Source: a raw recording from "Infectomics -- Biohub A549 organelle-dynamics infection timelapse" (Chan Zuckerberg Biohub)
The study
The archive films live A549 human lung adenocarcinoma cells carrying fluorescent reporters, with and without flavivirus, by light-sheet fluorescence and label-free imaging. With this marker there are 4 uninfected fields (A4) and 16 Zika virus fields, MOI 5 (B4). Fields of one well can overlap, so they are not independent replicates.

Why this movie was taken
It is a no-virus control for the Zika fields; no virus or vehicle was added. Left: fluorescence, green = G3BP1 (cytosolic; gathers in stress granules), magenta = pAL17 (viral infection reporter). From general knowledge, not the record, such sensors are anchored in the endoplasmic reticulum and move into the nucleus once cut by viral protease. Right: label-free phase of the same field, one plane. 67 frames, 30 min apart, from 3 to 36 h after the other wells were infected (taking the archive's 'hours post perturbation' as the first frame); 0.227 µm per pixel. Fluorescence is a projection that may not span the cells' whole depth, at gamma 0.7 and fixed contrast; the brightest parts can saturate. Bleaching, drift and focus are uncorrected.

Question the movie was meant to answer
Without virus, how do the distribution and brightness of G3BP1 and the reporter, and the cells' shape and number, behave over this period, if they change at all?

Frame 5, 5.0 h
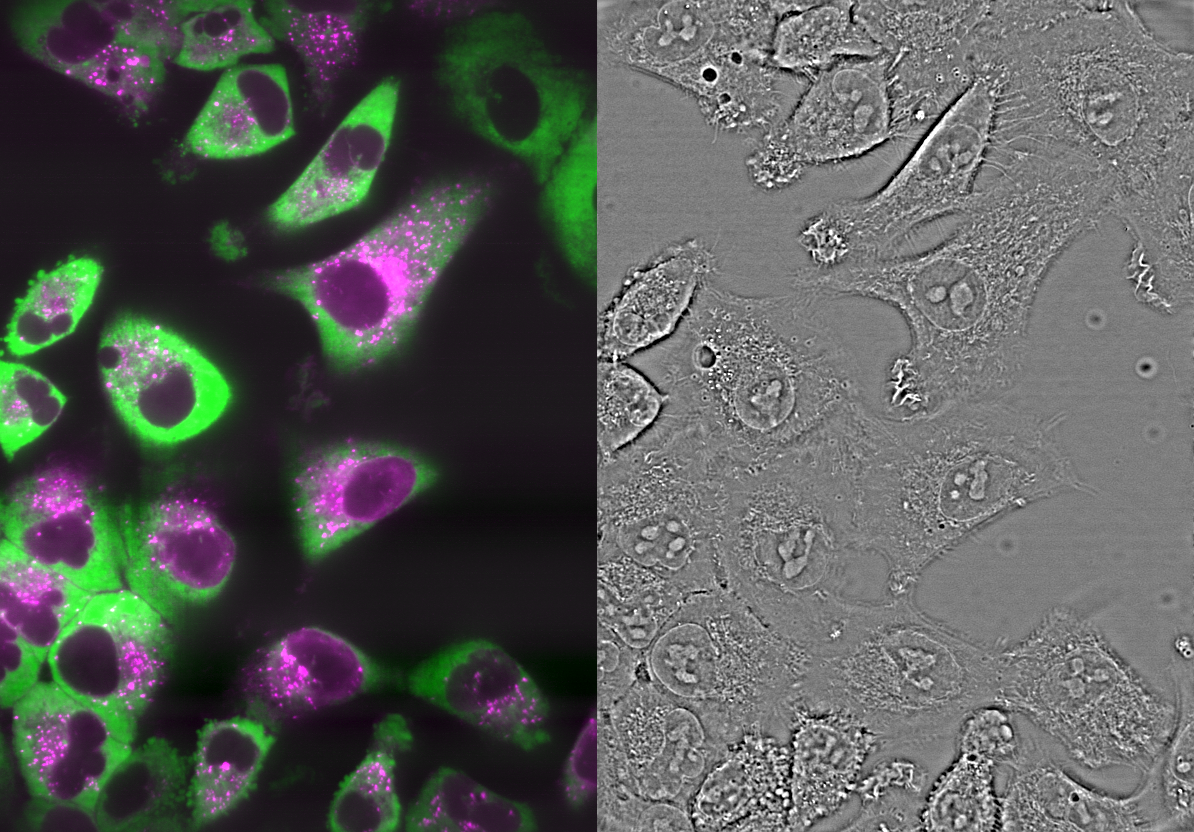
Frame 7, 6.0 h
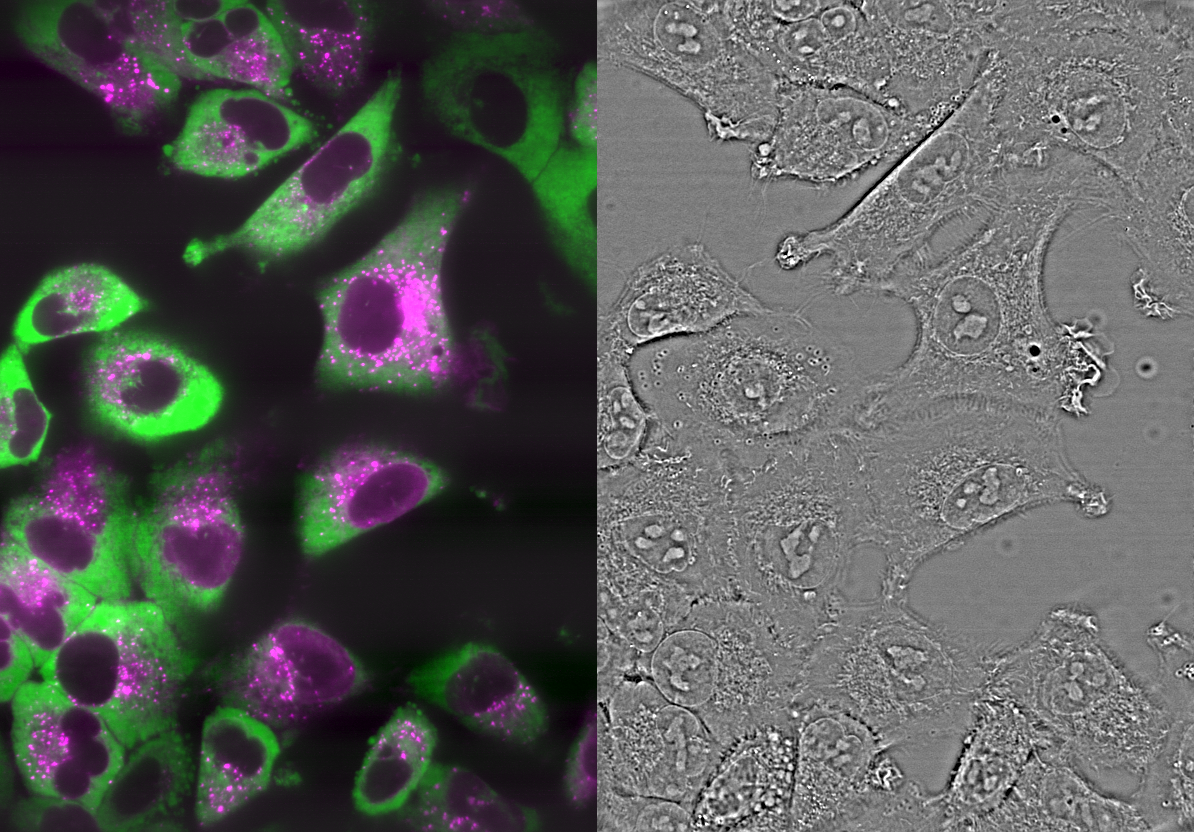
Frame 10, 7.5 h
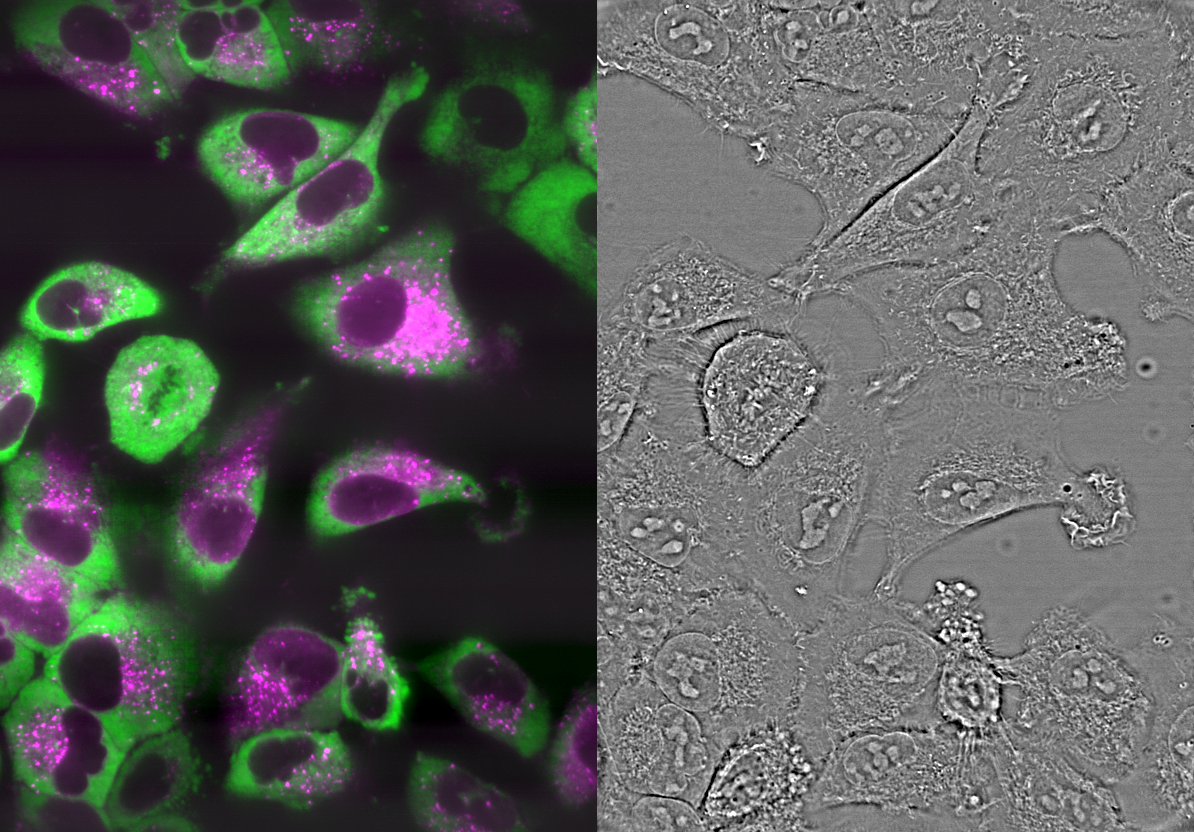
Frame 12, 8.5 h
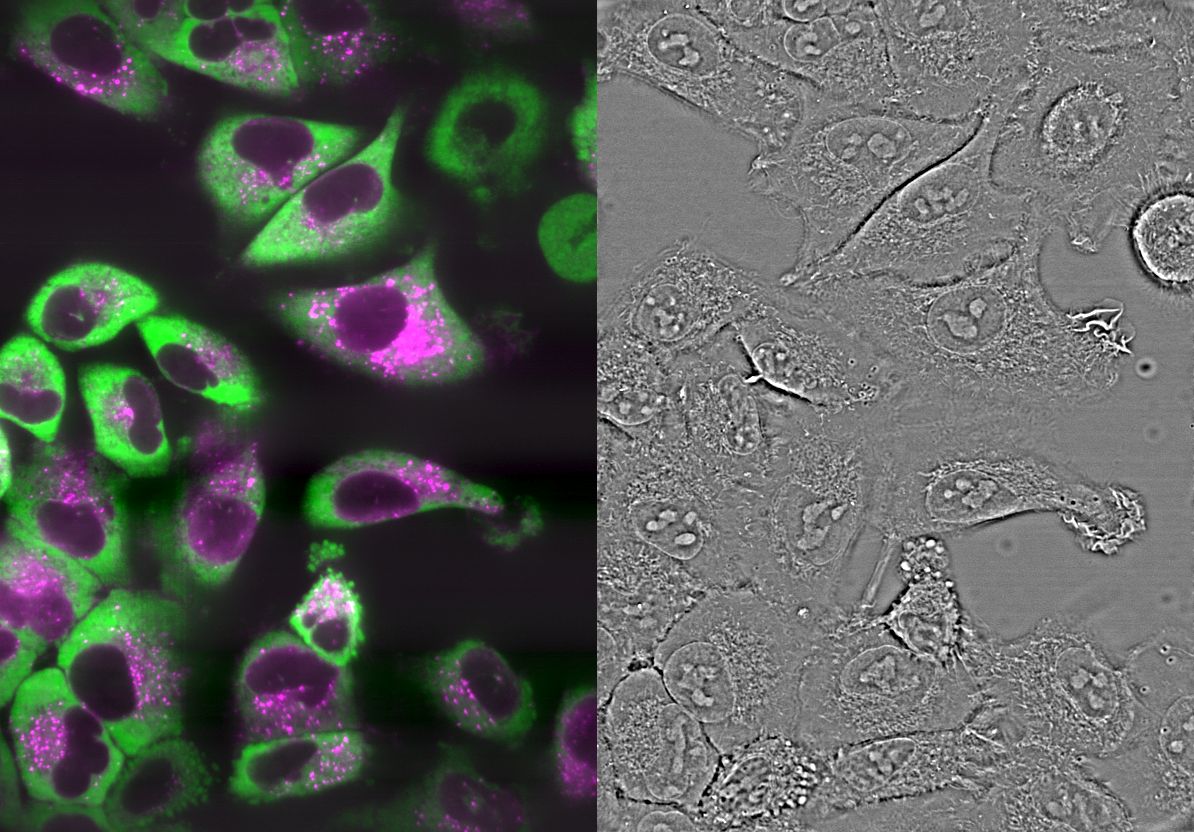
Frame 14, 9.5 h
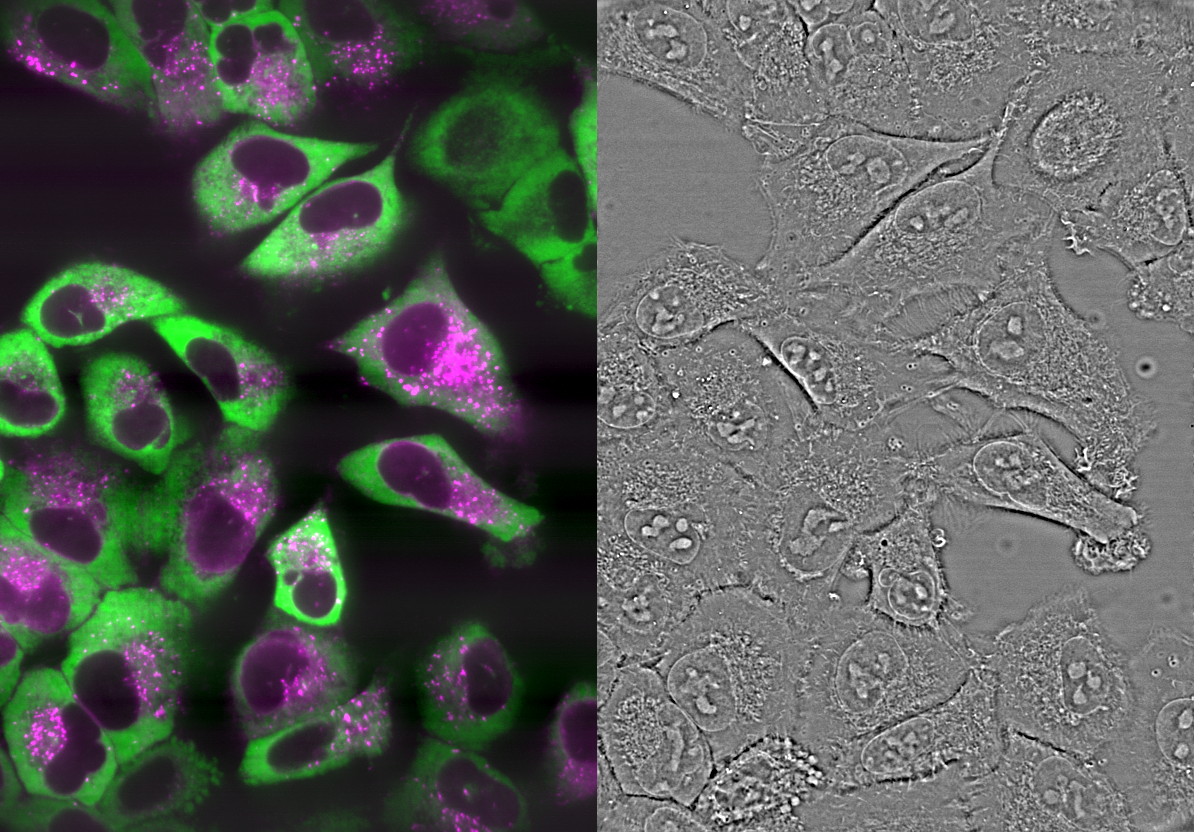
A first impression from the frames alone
A branched cytoplasmic streak inside one nucleus begins as a post-mitotic cleft and lasts almost a whole long cell cycle. The cleft between nuclear lobes (5-6 h) becomes a thin streak inside an otherwise oval nucleus by about 7 h, often Y-shaped, and can be followed to 34 h. It contains G3BP1 and some reporter, fitting a cytoplasm-filled envelope invagination. Nucleoplasmic reticulum is known, but following one from mitotic exit to the next mitosis is unusual. This cell took about 31 h to divide, against roughly 23.5 and 25.5 h for the second division's daughters; one cell cannot link streak and delay.

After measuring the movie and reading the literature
One nuclear streak lasts almost a cell cycle
In one of one cell followed this way, an uninfected lung cancer cell, a thin branched streak of cytoplasmic signal appeared within the outline of the nucleus soon after division, beside the nucleoli, and stayed about 27 hours until the next division; whether it is a deep channel or a surface groove is untested.

What cannot be shown comes first. These movies are projections, with no membrane marker and 30 min between frames. They cannot tell a deep channel from a groove on the nuclear face, nor exclude brief loss and re-formation. Projection could make a groove look like an isolated streak; it could not make a branching green signal without some cytoplasm or G3BP1 there.

What is seen, in 1 of 1 cell followed this way, is clear. The nucleus excludes G3BP1. After the mother divides at about 4.5 h, the upper daughter has a cleft in a bilobed nucleus at 5 h, an indentation on the right with a fine line entering at 5.5-6.5 h, and an isolated, often Y-shaped streak from about 7 h. It is present in sampled frames until it becomes diffuse at 34 h and is gone in mitosis at 34.5 h. At one nuclear position the signal beats three control positions in 52 of 54 frames, median 51% against 8% of the cytoplasmic step; it loses in two frames and is nearly tied in two more. The position was chosen from the same frames. It drifts slightly and changes length, and an independent detector called it isolated in only 27 of 51 frames.

In phase, the streak lies among the main nucleolar masses in 13 overlaid frames, as a nucleolus-associated infolding would. An infolding of the envelope is the best reading (about 80%). That it is the 5 h cleft, closed over, is likely but inferred; the indentation changes side between frames 5 and 6.

Persistence is not general here. Of three cells with a full cycle in this movie, one kept a streak in sampled frames. Of 137 track fragments in five movies, 5 had an isolated streak in at least half their frames, and none elsewhere spanned a cycle. One nucleus went from notch to streak and back to notch; another carried a streak in a notch, with unclear frames, before its mitosis. These support infoldings but warn that streak and notch can be two views of one shape. The suggested link with slow division is unsupported: one cell of about 31 h, another family for comparison, and a sister that left the field.

The kind of structure is known. A review reports live-imaged invaginations highly stable in interphase, contact with nucleoli, and a 1997 proposal of post-mitotic origin. Formation without mitosis is also reported, and post-mitotic folding was filmed with progerin. What remains is a single cell-cycle-long example; the older originals could not be opened.

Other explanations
(1) Groove or fold on the upper or lower nuclear face seen in projection, about 35%; it is a subtype of the infolding above. For: unknown depth, notch-streak conversion, brightness under half the cytoplasmic step in nearly half the frames. Against: position among nucleoli in one phase plane and brightness of at least 0.8 of the step in 7 of 11 frames 46-56. Not decided. (2) Overlying cell or debris, about 3%: against, it moves with this nucleus for about 27 h and ends at its mitosis. (3) Intranuclear G3BP1 body or nucleolar signal, about 7%: against, it lies between nucleoli and seems continuous with cytoplasm early; no membrane marker excludes it. (4) Loss and re-formation, about 15%, compatible with an infolding: against, 52 of 54 frames above controls at one place; for, ties at 60 and 63, losses at 12 and 62, changing shape and x drift, 30-min gaps. (5) Camera, stripe or compression artefact, <1%: a branching streak moving with one nucleus; dark bands elsewhere are horizontal.

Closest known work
Nearest opened: PMC9243388 (review, passages read). Same: it reports that Broers et al. 1999, by long-term live GFP-lamin imaging, found double-membrane invaginations highly stable during interphase; that Fricker et al. 1997 proposed origin from unresolved infoldings at envelope reassembly; and that they associate with nucleoli. Left as new: one example in A549, seen by G3BP1, sampled from mitotic exit to next mitosis; the passages read do not describe this, but the 1997 and 1999 originals were not opened and may. PMC5547041 (opened at passages): channels can form in interphase without mitosis; induced, no cycle-long following in the passages read. PMC13327547 (opened at passages): folds and lobes appear after mitosis in live progerin-expressing cells; abnormal lamin, 7 h of imaging. PMC13761373 (abstract only): long-lived nuclear blebs, typically forming within 12 h of mitosis; outward, not inward.

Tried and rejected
First tracking drifted to other objects (discarded), replaced by hand-placed centres; a check leaks into perinuclear cytoplasm in some frames, and only 38 of 59 frames were used for geometry. Sister cycle length: lost off the left edge. The automatic survey misses streaks touching the outline and breaks tracks; the low Zika value is not interpreted, as one field with reporter entering nuclei. In 00_1000 a candidate at frames 23-29 was a transient reporter deposit before division, not a match. In 00_1001 the streak-in-notch was not clear at sampled frames 15-19, so its persistence over frames 1-35 is not continuous; one daughter of that division showed at most small spots later, not a matching streak. Searches found no cycle-long follow-up of one channel; open-access abstracts and titles only.

